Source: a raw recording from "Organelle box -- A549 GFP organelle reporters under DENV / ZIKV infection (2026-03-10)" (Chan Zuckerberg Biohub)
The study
Live A549 human lung adenocarcinoma cells, each well carrying one GFP-tagged organelle marker (NPM1, H2BC21, ACTB, SLC3A2 or G3BP1), were imaged in 3D every 6 h on a spinning-disk confocal, in Dengue-infected, Zika-infected and two uninfected control wells.

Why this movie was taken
It is one of 16 NPM1 fields from the Zika well (D1), part of a collection made to follow organelles and cell shape with and without virus; it was not chosen for what it shows. Left: GFP-NPM1, a nucleolus marker, as the archive's maximum projection, which may miss part of the cells' depth (gamma 0.7, fixed contrast; brightest parts can saturate). Right: label-free phase, one plane, reconstructed from brightfield. Scale 0.353 µm per pixel. There are only 4 frames, at 0, 6, 12 and 18 h after the first; filming began a few hours after virus was added (exact delay and dose not given). No channel reports which cells are infected. Cells can move, divide or detach unseen between frames. Bleaching, drift and focus are uncorrected. Fields of one well may overlap and are not independent replicates.

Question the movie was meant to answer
In a Zika-exposed well, do the NPM1 signal, the nuclei and the cells' appearance in phase change over 18 h, and if so how, compared with uninfected wells?

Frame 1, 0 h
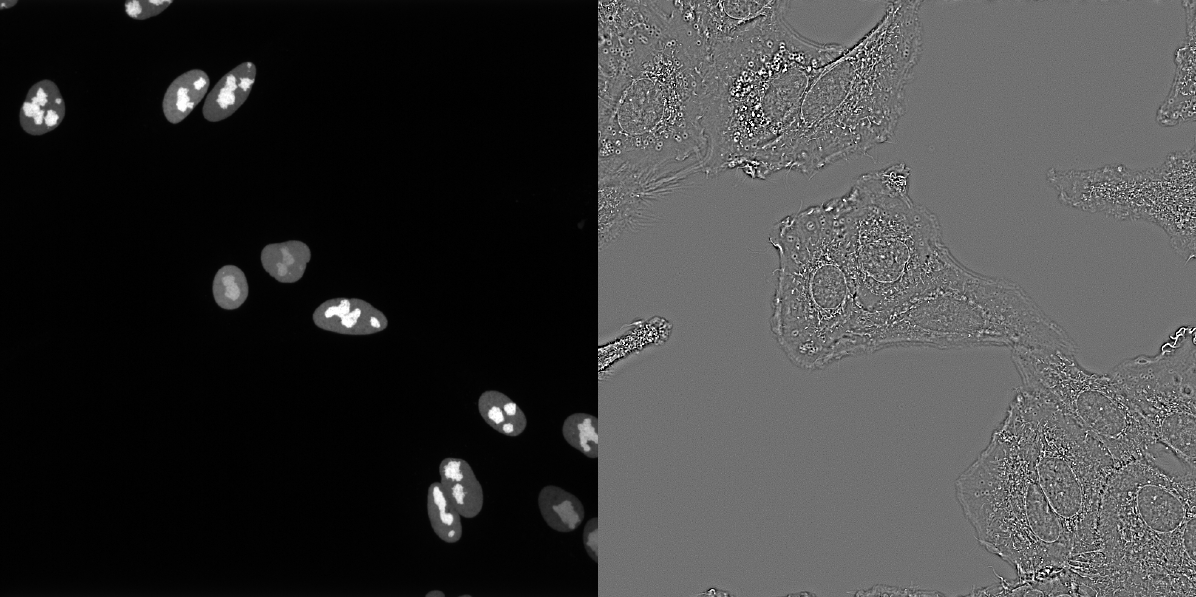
These A549 cells make ribosomes in their nucleoli, where RNA polymerase I transcribes rDNA and the new rRNA matures outward into the granular component. NPM1 helps build that outer layer by binding rRNA and other proteins, while a mobile pool exchanges with the nucleoplasm, so GFP-NPM1 reports both nucleolar shape and partitioning. Zika virus replicates on ER membranes in the cytoplasm, but in other work flavivirus capsid reaches nucleoli and NS5 enters the nucleus, and in infected neural progenitors nucleolar NPM1 falls by about 40% relative to nucleoplasm [PMC5709411]. The experiment asks whether infection disturbs nucleoli, nuclei or cell shape.

The cells are now mostly spread and attached in small groups with thin, ruffled margins. Most nuclei are smooth ovals whose large, lobed nucleoli hold intense NPM1, consistent with active ribosome production. Two neighbours in the central group, one with an indented nucleus, differ: their nucleoli are only about twice as bright as nucleoplasm, against roughly five times elsewhere, although their nucleoplasm is as bright as or brighter than most. That suggests weaker NPM1 partitioning, probably from nucleolar stress, cell-cycle stage or altered tagging; uninfected fields hold similar cells, so it needs no virus. A dim lower cell is weak in both pools, with a ratio near four, so it more likely carries little tagged protein. One upper cell packs round, high-contrast vesicles or droplets beside its nucleus. Vacuolation is known in Zika infection, but lipid droplets or lysosomes could look similar. Neither feature identifies an infected cell.

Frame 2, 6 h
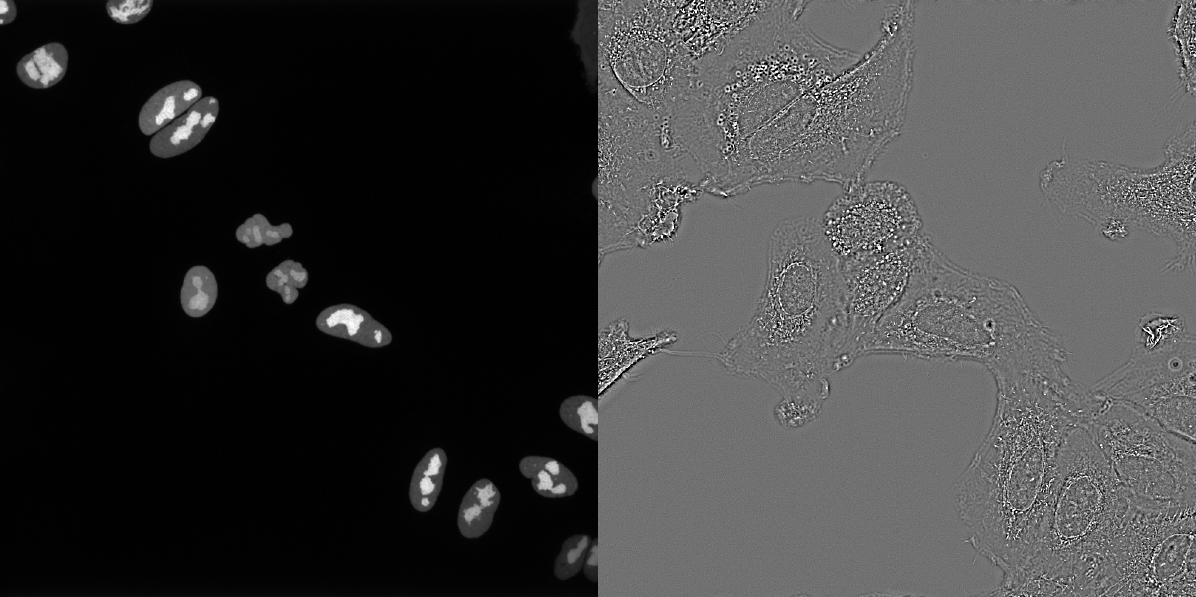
The central cell with the indented nucleus most likely divided during this interval. Its single nucleus has been replaced by two smaller, deeply lobed ones, and phase shows two compact, granular cells in its place, as if daughters are still respreading. Each new nucleus holds several small NPM1 bodies, fitting nucleoli that have rebuilt after mitosis and not yet fused. Such marked lobing may be early-G1 reshaping or a faulty division; nuclear fragmentation in a dying cell remains possible, and the event itself fell between frames.

Both presumed daughters keep the dim nucleoli and bright nucleoplasm, as does their oval neighbour, with the nucleolar signal still only about twice the nucleoplasm. Persistence over 6 h, apparently through mitosis, weakens my cell-cycle explanation. It favours a stable, inherited difference in how tagged NPM1 partitions, because a simple difference in amount should scale both pools; lasting stress is not excluded.

Elsewhere nucleoli stay intense, some in fewer, larger masses, probably through fusion. The upper cell's vesicles look sparser and spread around its nucleus, so vacuolation has not visibly advanced.

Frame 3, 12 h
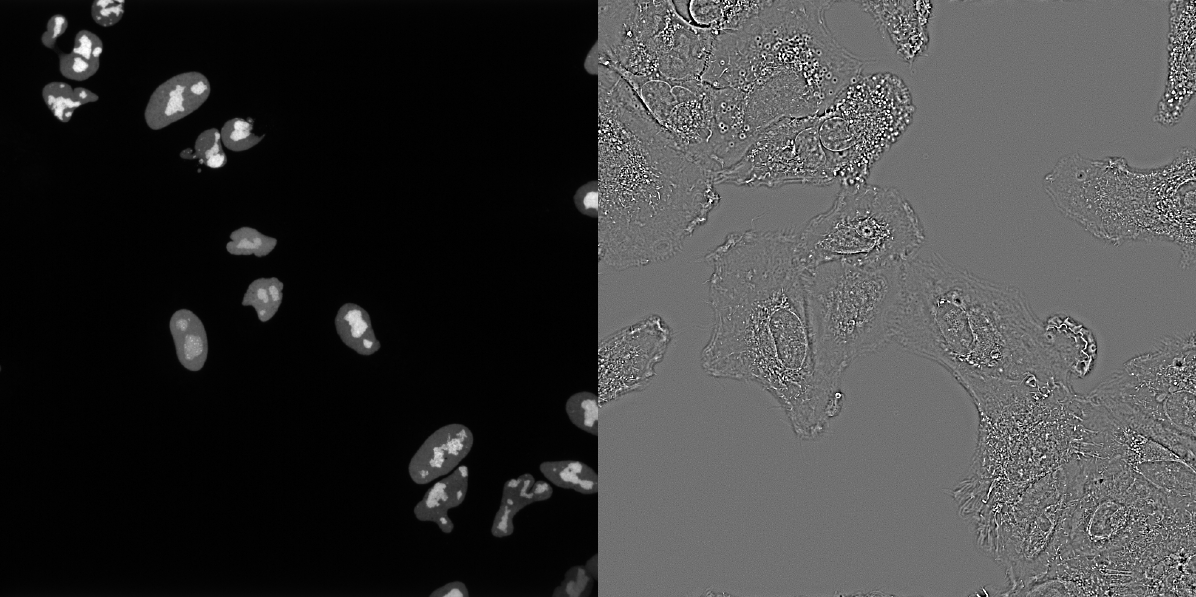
Several cells in this field are probably dividing and rebuilding misshapen nuclei. One of the two paired upper ovals has given way to two small nuclei with bright nucleoli, one with a pointed tail and the other beside NPM1-positive fragments, in compact, vesicle-rich cells. At the upper left, where one oval stood, there are now three irregular nuclei; a thin NPM1-filled strand joins the smallest to its neighbour. That is the clearest sign here of a nuclear bridge left by incomplete chromosome separation, although one nucleus may have moved in. In the lower group, two irregular, lobed nuclei have likewise replaced an oval. Its neighbour's nucleus has grown about 50% in area, more than interphase growth alone would readily give, so it has probably flattened too. Early nuclear breakup could mimic some of these shapes, and no mitosis was caught.

The central presumed daughters have flattened and their nuclei have become less lobed, with nucleoli merging into fewer bodies, favouring post-mitotic recovery. Their nucleoli stay dim, as does their oval neighbour's, whose larger nucleolus now looks speckled.

A new crescent-shaped cavity curves around the nucleus of a cell above the upper-left nuclei. Zika causes lagging chromosomes and micronuclei in neural progenitors [PMC5180086], but lobed nuclei and micronuclei also occur in this study's uninfected fields, so shape alone cannot implicate the virus. Most nucleoli remain intense, with no general NPM1 dispersal.

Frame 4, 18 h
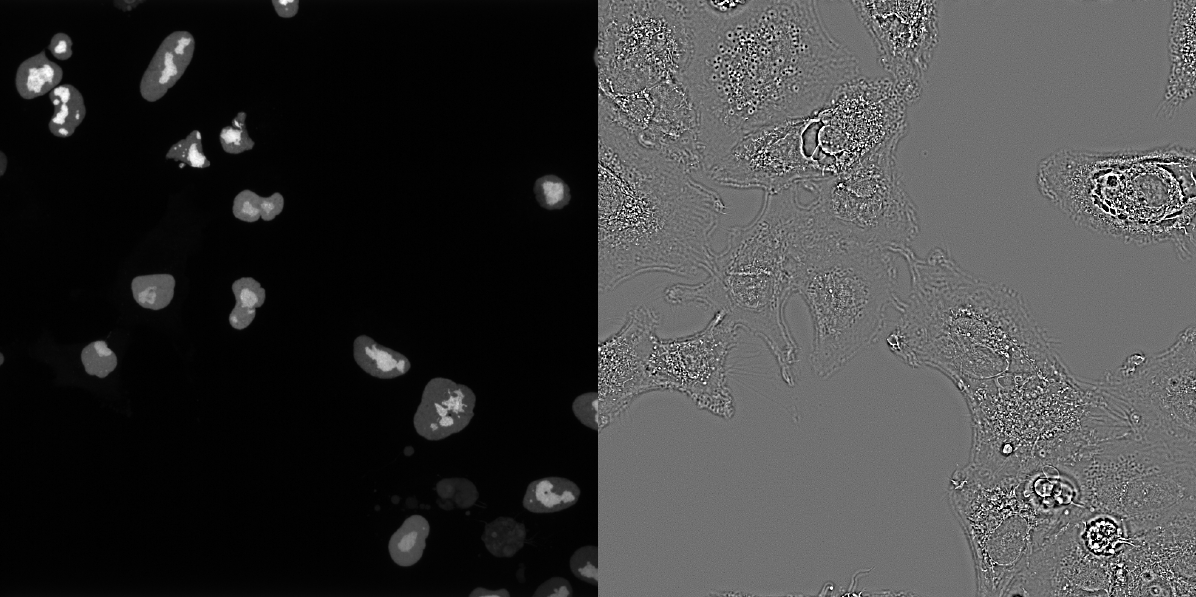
In the lower group, two cells are probably dying. The irregular, lobed pair I read as post-mitotic at 12 h has gone; near their places sit two compact, blebbed or vacuole-filled bodies whose NPM1 is faint and diffuse, with no bright nucleoli, beside scattered dim fragments. Their total NPM1 signal is only about a sixth of a nearby nucleus's, whereas mitotic cells in uninfected fields spread diffuse NPM1 through a larger, uncollapsed cell. That fits apoptosis or lysis better than mitotic rounding, but whether faulty division, virus or both drove it is unknown. A smooth nucleus nearby has the bright nucleoplasm and dim nucleolus of the central family, unlike the lost pair, so it probably moved in. At the top edge, a compact, NPM1-poor body has replaced the cell with the crescent cavity, perhaps a third death.

The dim central oval has probably divided, since two smaller nuclei with equally dim nucleoli replace it. A faint NPM1 haze fills both cells' cytoplasm and could be protein not yet reimported after mitosis. This again favours an inherited difference.

I called the older central daughters recovering, but both nuclei are now deeply bilobed, so their defect persists. The upper misshapen pair survives with bright nucleoli, though a large cavity now lies against one of its nuclei.

The right-hand cell also has large new vacuoles around its nucleus, while the upper cell's vesicles lie scattered over its nucleus. Vacuolation, nuclear defects and death are compatible with Zika, but no marker shows infection here. Most intact nuclei keep strong nucleoli.

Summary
A549 cells concentrate NPM1 in the granular outer layer of nucleoli, where ribosomes mature, while a mobile pool fills the nucleoplasm. Nucleoli come apart at mitosis and rebuild and fuse afterwards.

At 0 h most cells were spread, with smooth oval nuclei and intense nucleoli; two central cells had much dimmer nucleoli. By 6 h one of these had probably divided, leaving two lobed nuclei. By 12 h misshapen nuclei had replaced ovals in the upper pair, at the upper left edge and in the lower group, some with tails, NPM1-positive fragments or a strand joining two nuclei. The central daughters looked smoother, but were bilobed again at 18 h. By then the other central dim cell had probably divided too.

Also at 18 h, two compact lower bodies with faint, diffuse NPM1 were probably dying cells, near where the irregular 12 h pair had been; a third may lie at the top edge. Large cavities appeared beside nuclei at 12 and 18 h.

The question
Partly. NPM1 stayed concentrated in most intact nuclei: in bright nucleoli it remained about five times nucleoplasm at all four times, within the range of four uninfected fields (4.6 to 6.1). Nucleolar peak brightness fell by about a quarter, but one uninfected field lost about 15%; some nucleoli were clipped at 0 h, so this is approximate.

Nuclei changed more clearly. Irregular outlines rose from 1 of 9 whole nuclei at 0 h and 2 of 10 at 6 h to 7 of 13 and 5 of 15 at 12 and 18 h. Uninfected fields stayed near one in seven (9 of 54 at 0 h, 13 of 85 at 18 h). A second Zika field was about one in three throughout, already 3 of 10 at 0 h, so it did not rise. The Zika well thus looks more irregular, but this is one well, with fields that may overlap.

In phase, some cells were compact and later spread, and large perinuclear cavities appeared here that by eye were not matched in uninfected fields at 18 h. Nuclei multiplied about as fast as in controls. No marker shows infection, so none of this can be assigned to the virus; wild-type A549 cultures can survive low-dose Zika for days [PMC7349056].

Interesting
1. Most presumed divisions by 12 h left misshapen nuclei, some beside fragments or a strand; the dim oval's at 18 h did not. This could mean chromosome missegregation or faulty envelope reassembly, from Zika, A549 instability or imaging stress. I am confident of the shapes, less of their mitotic origin. Filming every few minutes with chromatin and lamin markers, then staining for Zika envelope protein, in infected and control wells, would test it.

2. Dim nucleoli persisted through two presumed divisions (6 and 18 h), at about twice nucleoplasm, with nucleoplasm as bright as or brighter than elsewhere. Uninfected fields also hold many such cells, so Zika is not needed. Lower expression alone should dim both pools, so an inherited difference in nucleolar retention, perhaps from a variant tagged allele, is likelier. Confidence is moderate. Total NPM1 staining, allele sequencing, FRAP and nascent-rRNA labelling in sorted dim cells could test this.

3. One lower nucleus grew from about 190 µm² at 6 h to 330 µm² at 18 h, with a branched, broken-up nucleolus. It may be flattened, in late interphase, polyploid or under nucleolar stress; confidence is low. DNA content, EdU and RNA polymerase I staining would help.

